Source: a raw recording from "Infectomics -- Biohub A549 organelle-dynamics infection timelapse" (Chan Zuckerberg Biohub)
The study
Live A549 human lung adenocarcinoma cells carrying fluorescent reporters are imaged in 3D over time on Mantis, a correlative label-free and light-sheet microscope, in three conditions: uninfected, dengue virus (MOI 5) and Zika virus (MOI 5), with 81 fields per condition for this marker set.

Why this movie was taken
It is one of many fields collected to record cell and organelle dynamics during infection, and was not chosen for what it shows. This field is from the uninfected control, well B2 (no virus or vehicle added). Left: fluorescence, green = CAAX-mScarlet (plasma membrane), magenta = H2B-IFP (nucleus). Right: label-free phase of the same field, one plane. 11 frames, 120 min apart, from 5 h to 25 h after the other wells were infected (taking the archive's 'hours post perturbation' as the first frame); 0.260 µm per pixel. Fluorescence is a projection that may not span the cells' whole depth, shown with gamma 0.7 and fixed contrast; the brightest parts can saturate. There is no correction for bleaching, drift or focus. No channel reports infection. Fields of one well can overlap, so they are not independent replicates.

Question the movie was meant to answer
The record states none for this field; as a control, what do the shape, position, number and nuclei of uninfected cells do over these 20 h, if anything?

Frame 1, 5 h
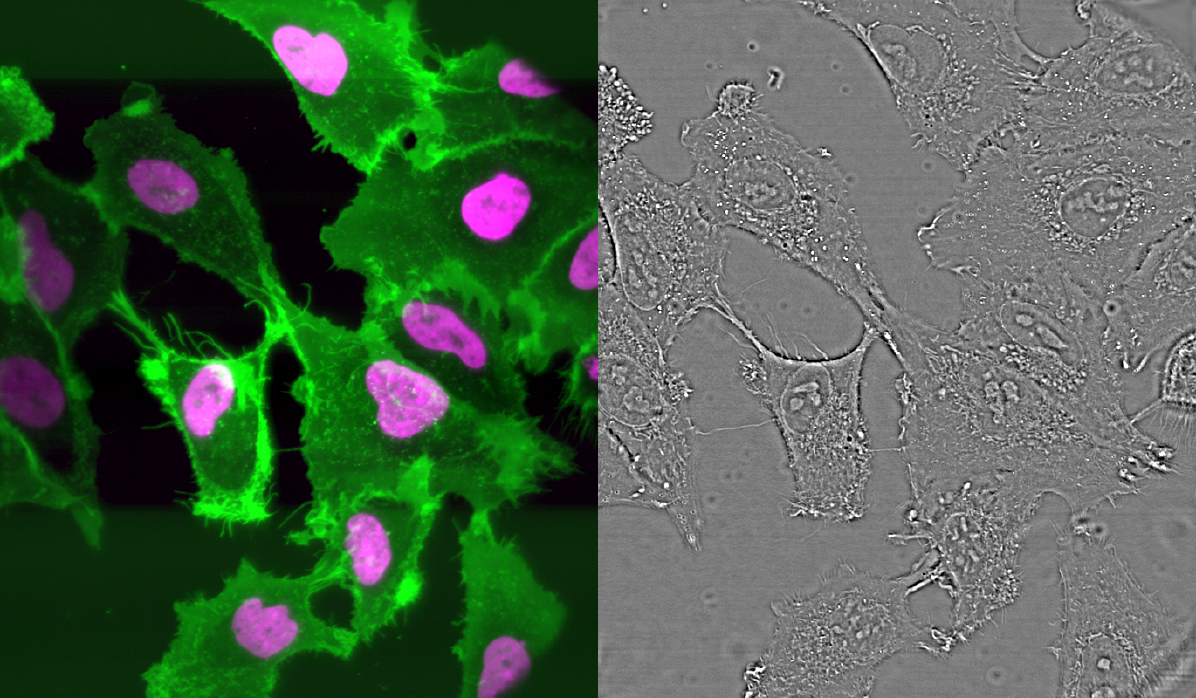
These are A549 cells, epithelial-like cells from a lung adenocarcinoma, growing as a loose, unfinished sheet. They crawl by pushing out actin-driven protrusions, gripping the substrate and pulling up the rear, and they also divide. The CAAX tail is lipid-modified and anchors mScarlet mainly in the plasma membrane, so it traces edges, folds and fine processes; H2B-IFP is built into chromatin and reports nuclear shape and mitosis. With no virus added, this field shows what the cells do unaided, the baseline for judging infected wells.

At 5 h the cells are mostly well spread and touch in places, leaving open ground to move into. One cell, cut by the right edge, is probably already in mitosis: phase shows it rounded up, retraction fibres fan from it, and the part in view holds a small, ragged clump of condensed H2B. All the other nuclei in view are in interphase: chromatin is uncondensed, with darker nucleolar areas matched by nucleoli in phase, and several nuclei are indented or bean-shaped. Phase-dense granules, probably vesicles and lipid droplets, cluster around the nuclei. The small, membrane-bright cell near the centre seems to be under tension: its smooth, inward-curving edge spans arms attached to its neighbours, as contractile actomyosin would produce. The thin membrane threads beside it could be retraction fibres or filopodia; one frame cannot separate them. Differences in CAAX brightness between cells may reflect reporter expression or cell thickness.

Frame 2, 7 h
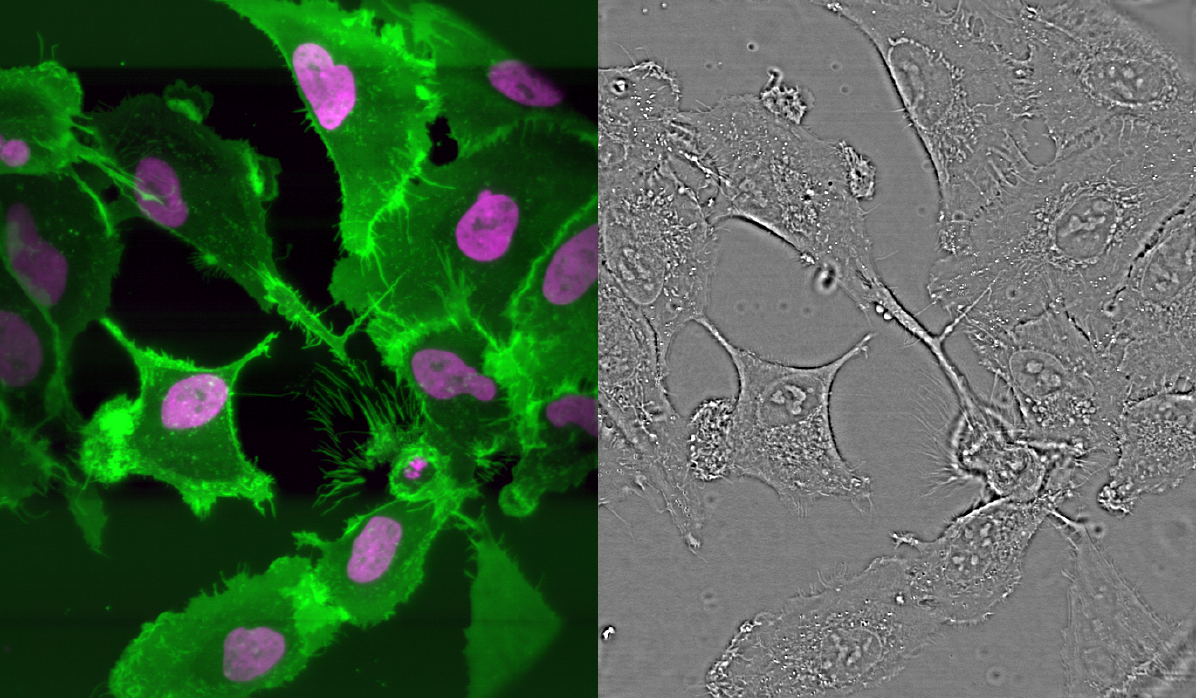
The large flat cell at the centre has let go of most of its territory and rounded up, probably to divide. Its broad interphase nucleus is gone; in its place a compact cell holds small, irregular clumps of condensed H2B. A fan of CAAX-lined threads covers ground its body occupied at 5 h; these are retraction fibres, membrane tethers left at old adhesions. In other cultured cells, such fibres anchor mitotic cells and guide respreading [PMC7614879]. Apoptosis could also shrink the cell and clump its chromatin, and the projection may cut through only part of a tall, round cell, so its fate must decide.

The rounded cell at the right edge has meanwhile flattened. A dim, indented, uncondensed nucleus now lies close to where its condensed H2B was, so this is probably one daughter respreading, with the other out of view.

The neighbour on the upper left now has a long, branched process reaching toward the central rounded cell. Probably they stayed attached and the shrinking cell drew it out, though active extension is possible. The small cell's right arm has come free of its neighbours yet keeps its concave edges, so substrate anchorage probably bears this tension. It has spread wider, with a new ruffled lobe on its left.

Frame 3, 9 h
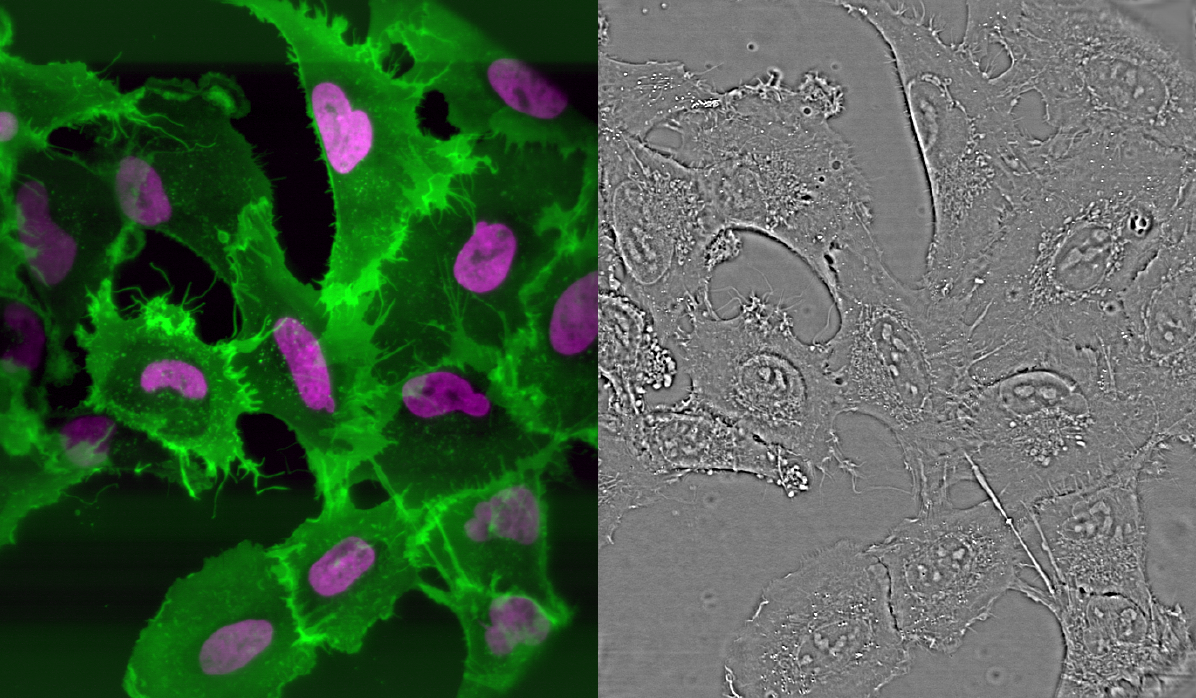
The central rounded cell has left its condensed state and respread. No rounded cell or shrunken remnant is left there, and a spread cell with an elongated, uncondensed nucleus now occupies the ground beside its former retraction-fibre fan. That weakens the apoptosis reading and fits an exit from mitosis. Whether it divided is open. The new nucleus has the H2B brightness expected of that cell's lineage, but no second nucleus of matching brightness has appeared, so one daughter may be hidden or the cell may have returned to interphase without separating. A small bud sits at one end of the nucleus. In other cells such buds can form from chromatin bridges or during interphase [PMC2851613].

Two dim, lobed nuclei in adjoining cells on the lower right have only about half that brightness. They match the dim nucleus that has left its place at the right edge, so they are more likely incoming neighbours than daughters of the central cell.

The small cell has given up its tensed arms and concave outline for a fringe of spiky protrusions, and its ruffling has moved from the left flank to the upper edge. Probably its old anchors released and actin assembly shifted around its margin. Its nucleus is now kidney-shaped, so the nucleus deforms without infection too.

The sheet has closed up around it: the upper-left neighbour's long process is no longer distinct, and CAAX-lined sheets crossing part of some nuclei suggest that cells overlap.

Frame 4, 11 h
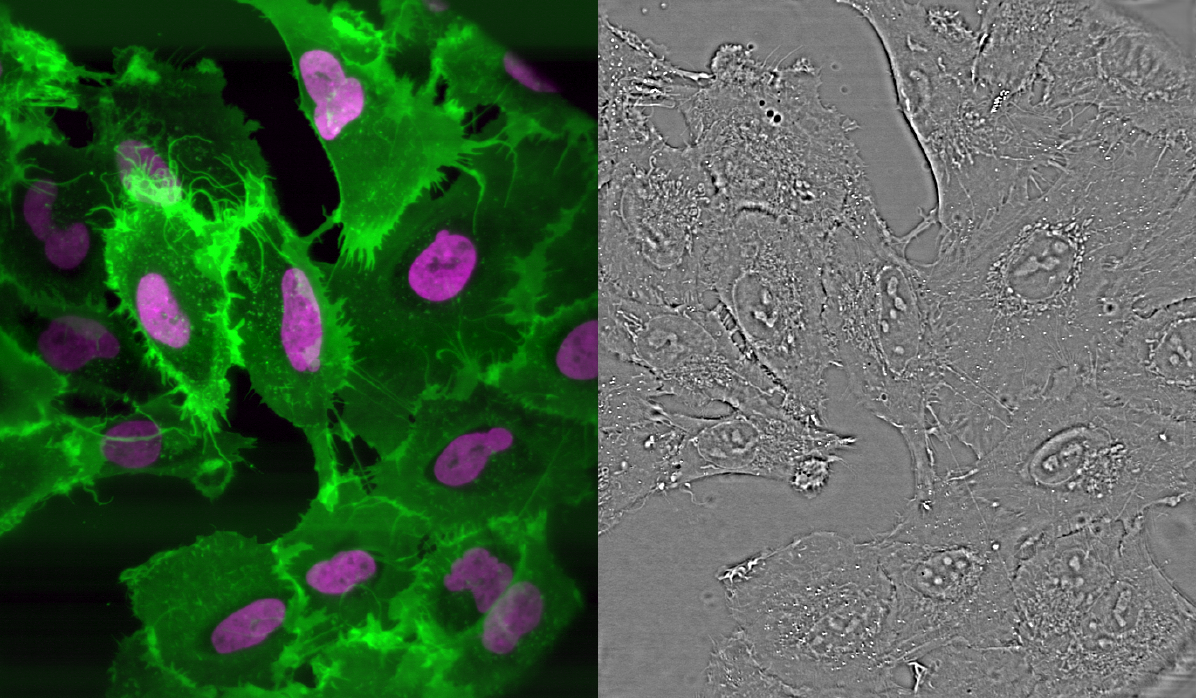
The small cell has crawled toward the upper-left neighbour and closed the gap between them. The upper edge that ruffled at 9 h became its front, which supports the idea that actin assembly there was setting its direction. That front now lies across the neighbour's nucleus in projection, with long, curling CAAX-lined processes beyond it, so it probably overlaps that cell instead of stopping on contact. Its kidney-shaped nucleus has become a smooth oval aligned with the cell's long axis: the earlier indentation was reversible, probably reflecting cytoskeletal forces.

The large upper cell has withdrawn its lower sheet to a comb of short spikes, probably retraction fibres, and a thin strand still bridges the central cell to it.

On the lower right, the two dim nuclei now overlap, with no clear border between them. One cell may lie over the other, or they may share a cytoplasm; this frame cannot decide. No nucleus shows mitotic condensation.

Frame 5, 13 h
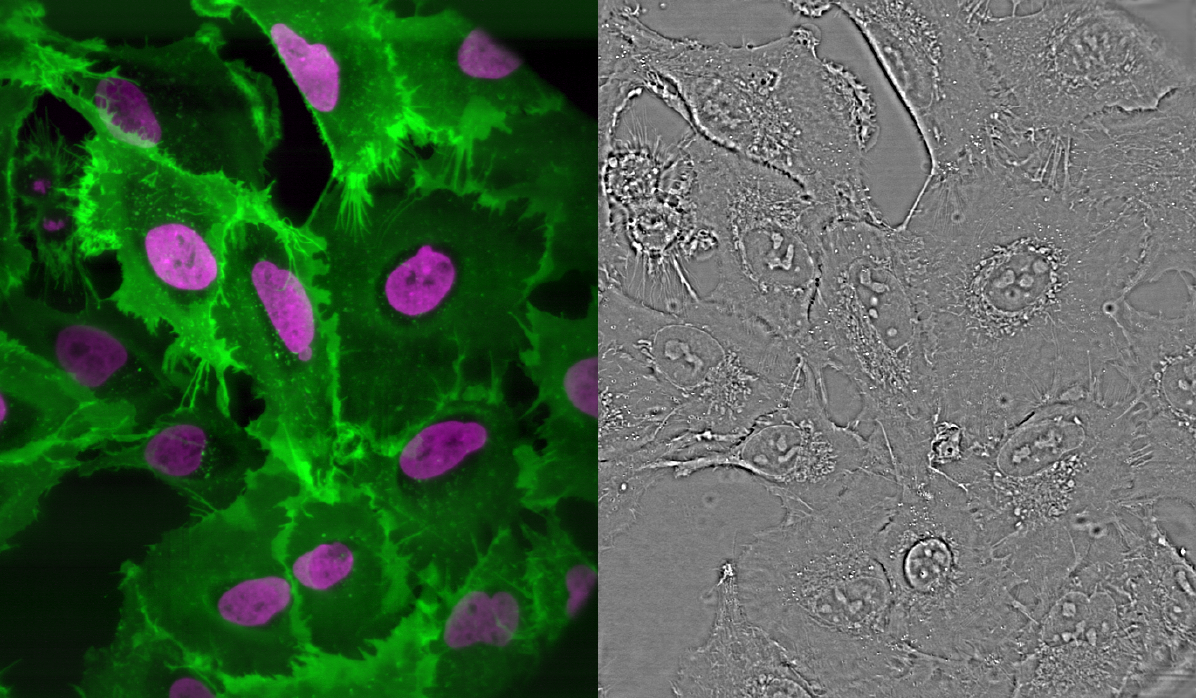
The cell at the left edge is probably dividing. Its broad, indented interphase nucleus is gone, and in its place phase shows two rounded bodies side by side, each matching a small, condensed H2B clump: the arrangement expected of late anaphase or telophase. Retraction fibres radiate from the pair, and nearby cells have not rounded with it. H2B looks scant for two full chromosome sets, perhaps because the projection misses part of these tall cells, so apoptosis stays possible until they respread.

The small cell has spread its ruffled margin toward the ground this cell gave up. Its upper front has lost the curling processes and settled into a smoother border still crossing the neighbour's nucleus, while its own nucleus has broadened, probably as squeezing forces eased.

On the lower right, one dim lobed nucleus remains, with another at the field edge. If these are the overlapping pair, they have separated, favouring two cells. The central cell's nucleus carries a small bud, so nuclear blebs also occur without virus.

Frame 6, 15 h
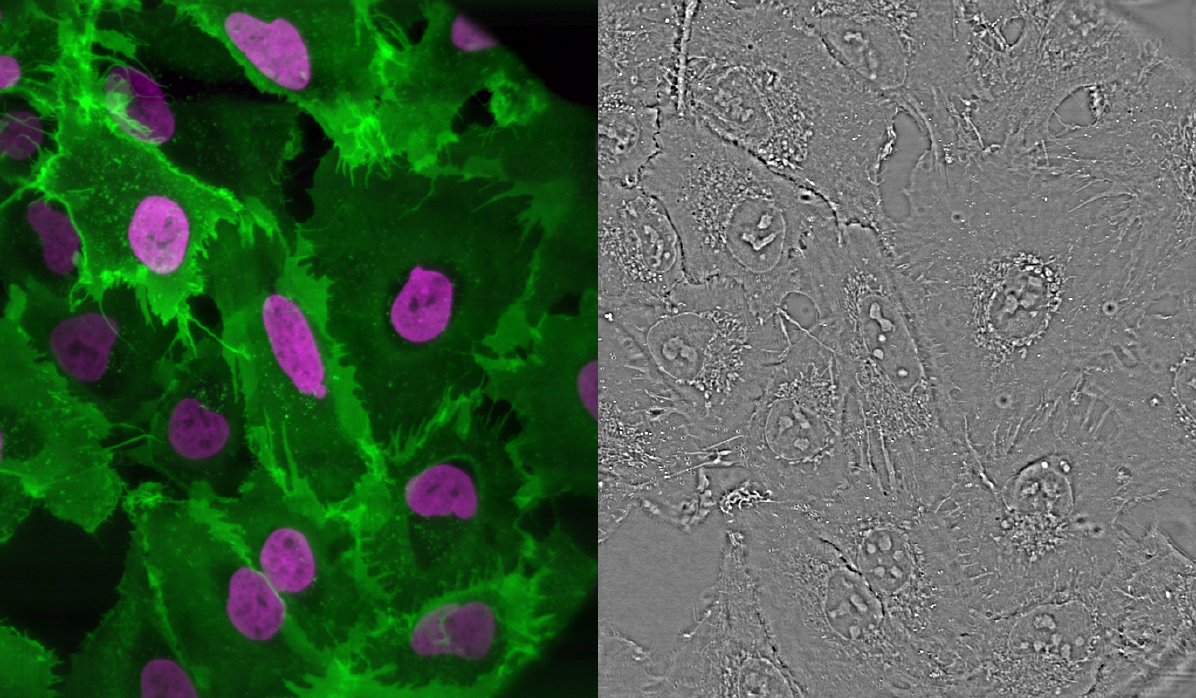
The left-edge cell has most likely completed division. Its two condensed H2B clumps have given way to two spread, uncondensed nuclei of similar dim brightness in the same area, and phase shows nucleoli in flattened cells. This makes apoptosis unlikely and fits the scant H2B at 13 h being a projection effect. Chromosomes decondensed and the cells respread within 2 h, although cytokinesis itself was not seen.

The small cell has pushed into ground the rounded pair left open. A corner of its left margin now reaches about 10 µm farther, between the two daughters, and the ruffles there have given way to a smooth edge that curves inward beside the lower daughter, probably where contact quiets protrusion and actomyosin tension shapes the border. On its other side it has pulled away from the central cell, leaving spikes and a thin tether.

The central cell's nucleus has lost its upper indentation and moved about 10 µm down the cell, yet keeps its terminal bud, so that bud outlasts the milder bending. Neighbours have spread into the upper gap and lower-left ground. Near the bottom, two nuclei have drawn almost together but a CAAX-lined boundary still separates them; their cells were already distinct neighbours when open ground lay between them at 5 h, so these are two tightly apposed cells.

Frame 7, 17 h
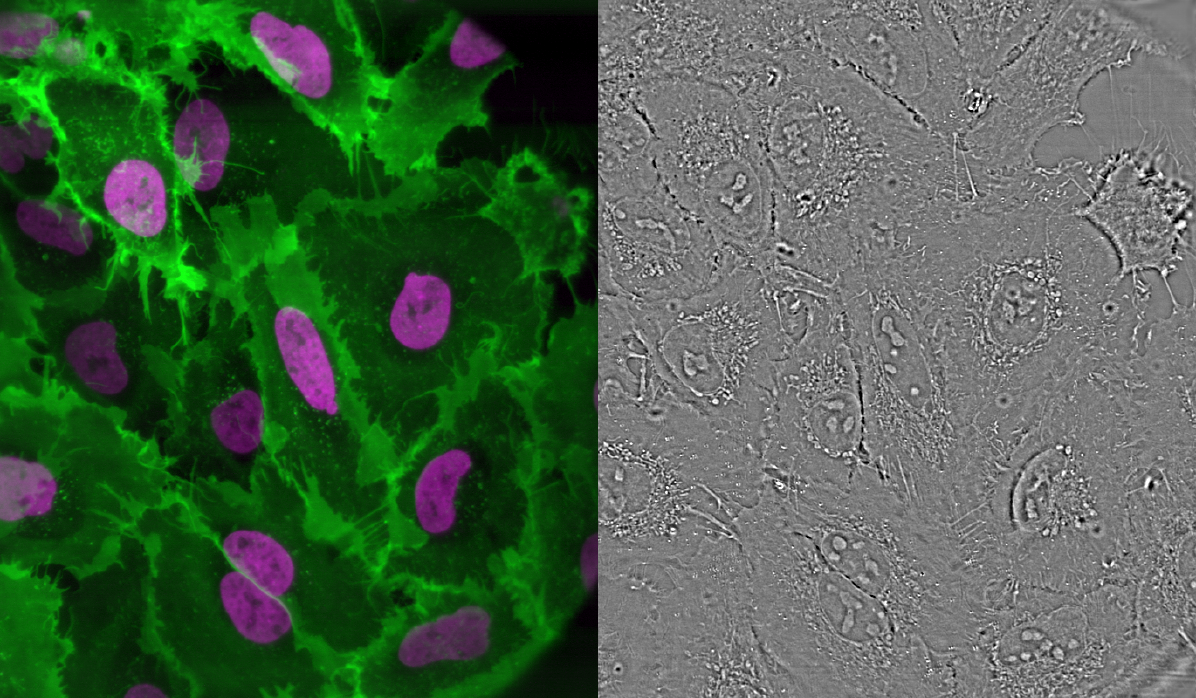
A cell at the upper right has rounded up, probably entering mitosis. Its body has contracted to a compact, high-contrast shape with inward-curved edges, fine retraction fibres cross the ground it gave up, and a small, faint H2B clump replaces any spread nucleus in the part in view. The clump is dim, perhaps because the projection misses much of a tall cell, so apoptosis stays possible until its outcome shows.

The small cell has pulled back from its upper-left neighbour, whose nucleus has also moved about 19 µm away. The front no longer covers that nucleus, apart from a spiky tuft with a long thread, probably left by retraction. The overlap was therefore temporary, lasting several hours. The small cell's lower end has narrowed to a spiky tail, and the central cell has spread a broad lamella from its upper end toward the vacated ground.

Elsewhere the sheet is closing. Spreading cells have filled the upper-middle gap and the lower-left ground, where a nucleus has come in from the edge.

The two lower nuclei have flattened against each other across an intact CAAX-lined boundary. The lower-right nucleus has become deeply bean-shaped around its granule cluster, probably the centrosomal side. The central nucleus keeps its bud.

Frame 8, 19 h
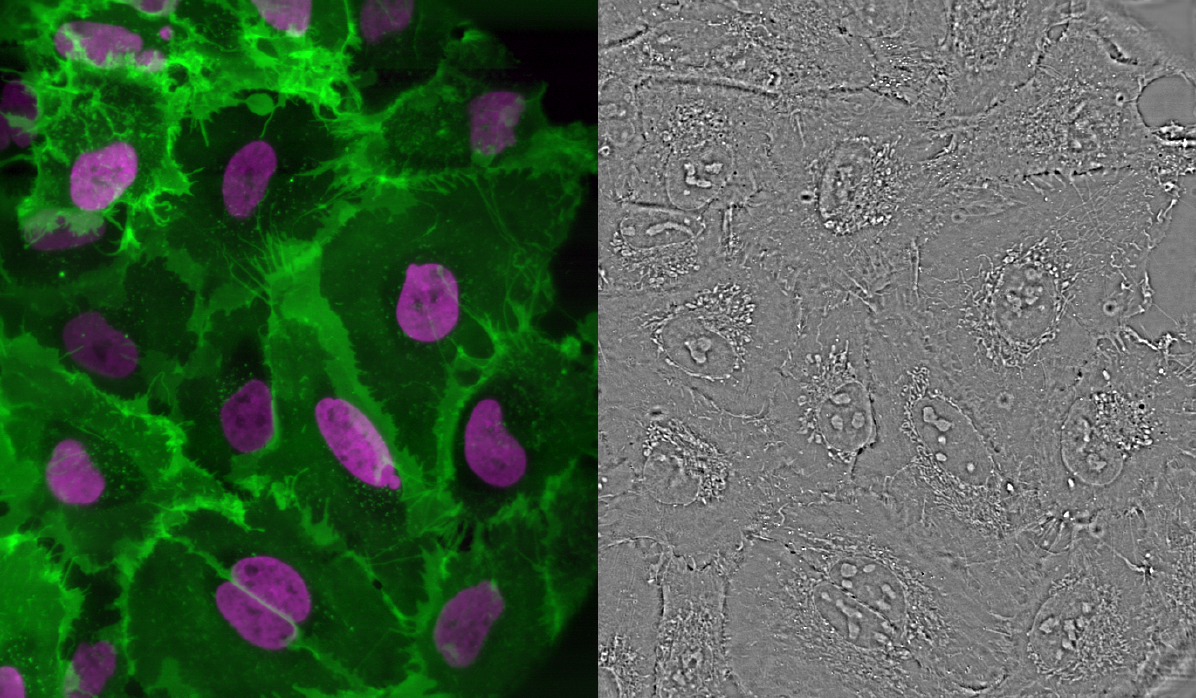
The central cell is running toward the lower right, and its earlier upward lamella has failed. The lamella it spread from its upper end at 17 h has pulled back, leaving a fan of CAAX-lined retraction fibres, while its nucleus has moved about 25 µm, its longest step so far. The nucleus was already drifting down the cell before this, so the lamella was a brief competing protrusion and that end is now probably the rear. The nuclear bud has survived this move too.

The small cell has shifted its body away from its upper-left neighbour, whose nucleus is now clear of its spikes. Its opposite margin now lies over the nucleus of the cell below, the lower of the two daughters from the left-edge division, so it has swapped one overlap for another. Curling processes remain on the side it left.

The rounded upper-right cell is no longer seen, and cells have spread across most of the gap. A dim, lobed, uncondensed nucleus lies in that area; it could be a daughter, but one that has moved in from the edge would look the same. The two lower nuclei fit together as halves of an oval, still divided by CAAX signal. At the top edge, small H2B bodies beside a nucleus, present since it came into view at 17 h, could be micronuclei or lobes. No mitotic figure is visible.

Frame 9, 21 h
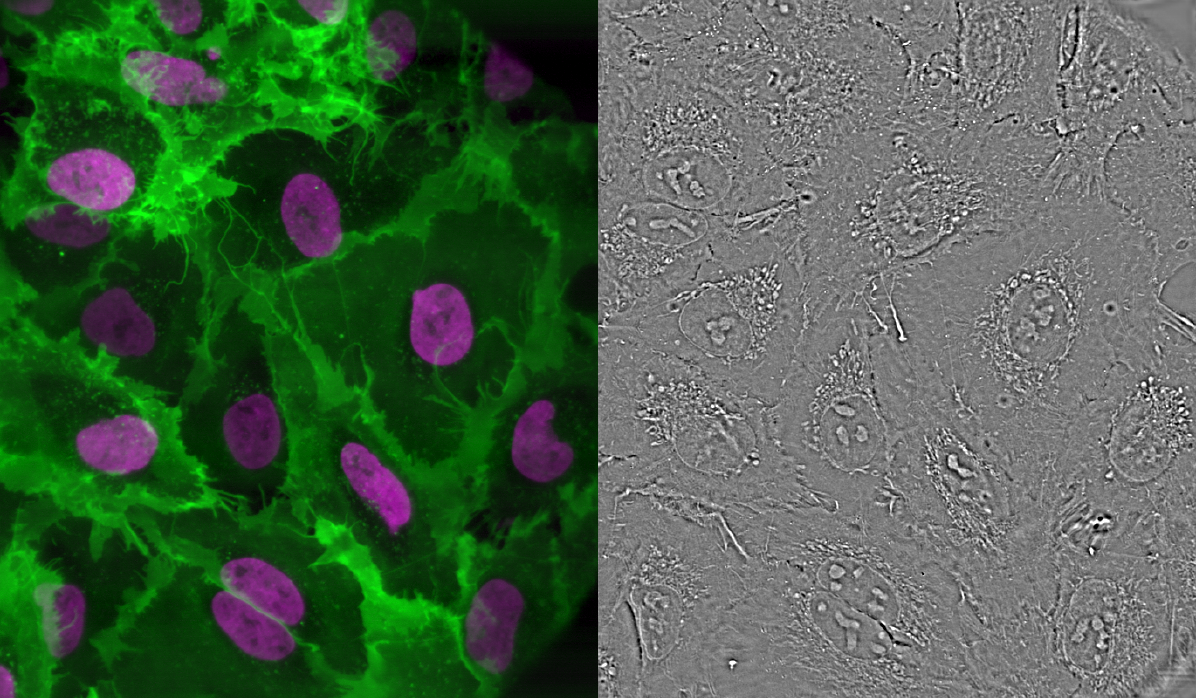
The central cell has drawn in the end it was abandoning. Its fan of retraction fibres has given way to a narrow, tapering tail, and its nucleus has moved farther toward the lower right, supporting the rear-retraction reading. Long, branched CAAX threads now run between this tail and the ruffled small cell, probably tethers stretched as they parted. The broad neighbour on the right has spread into the vacated ground; its ruffled margin just crosses the nucleus of the upper-middle cell, the small cell's former upper-left neighbour, which has itself moved toward it.

The small cell now only fringes the nucleus below, so this overlap is receding too. The central nucleus has narrowed and its round bud is now a small pointed tip at the same end; it may be partly hidden or drawn out. The upper nucleus still has a lobe and a separate H2B speck, favouring a micronucleus.

The paired lower nuclei remain divided by CAAX, and the line runs on past both nuclei into the surrounding borders. One granule halo seems to surround both, but as these nuclei belonged to separate cells before they met, two cells pressed together fit best. No mitotic figure is visible.

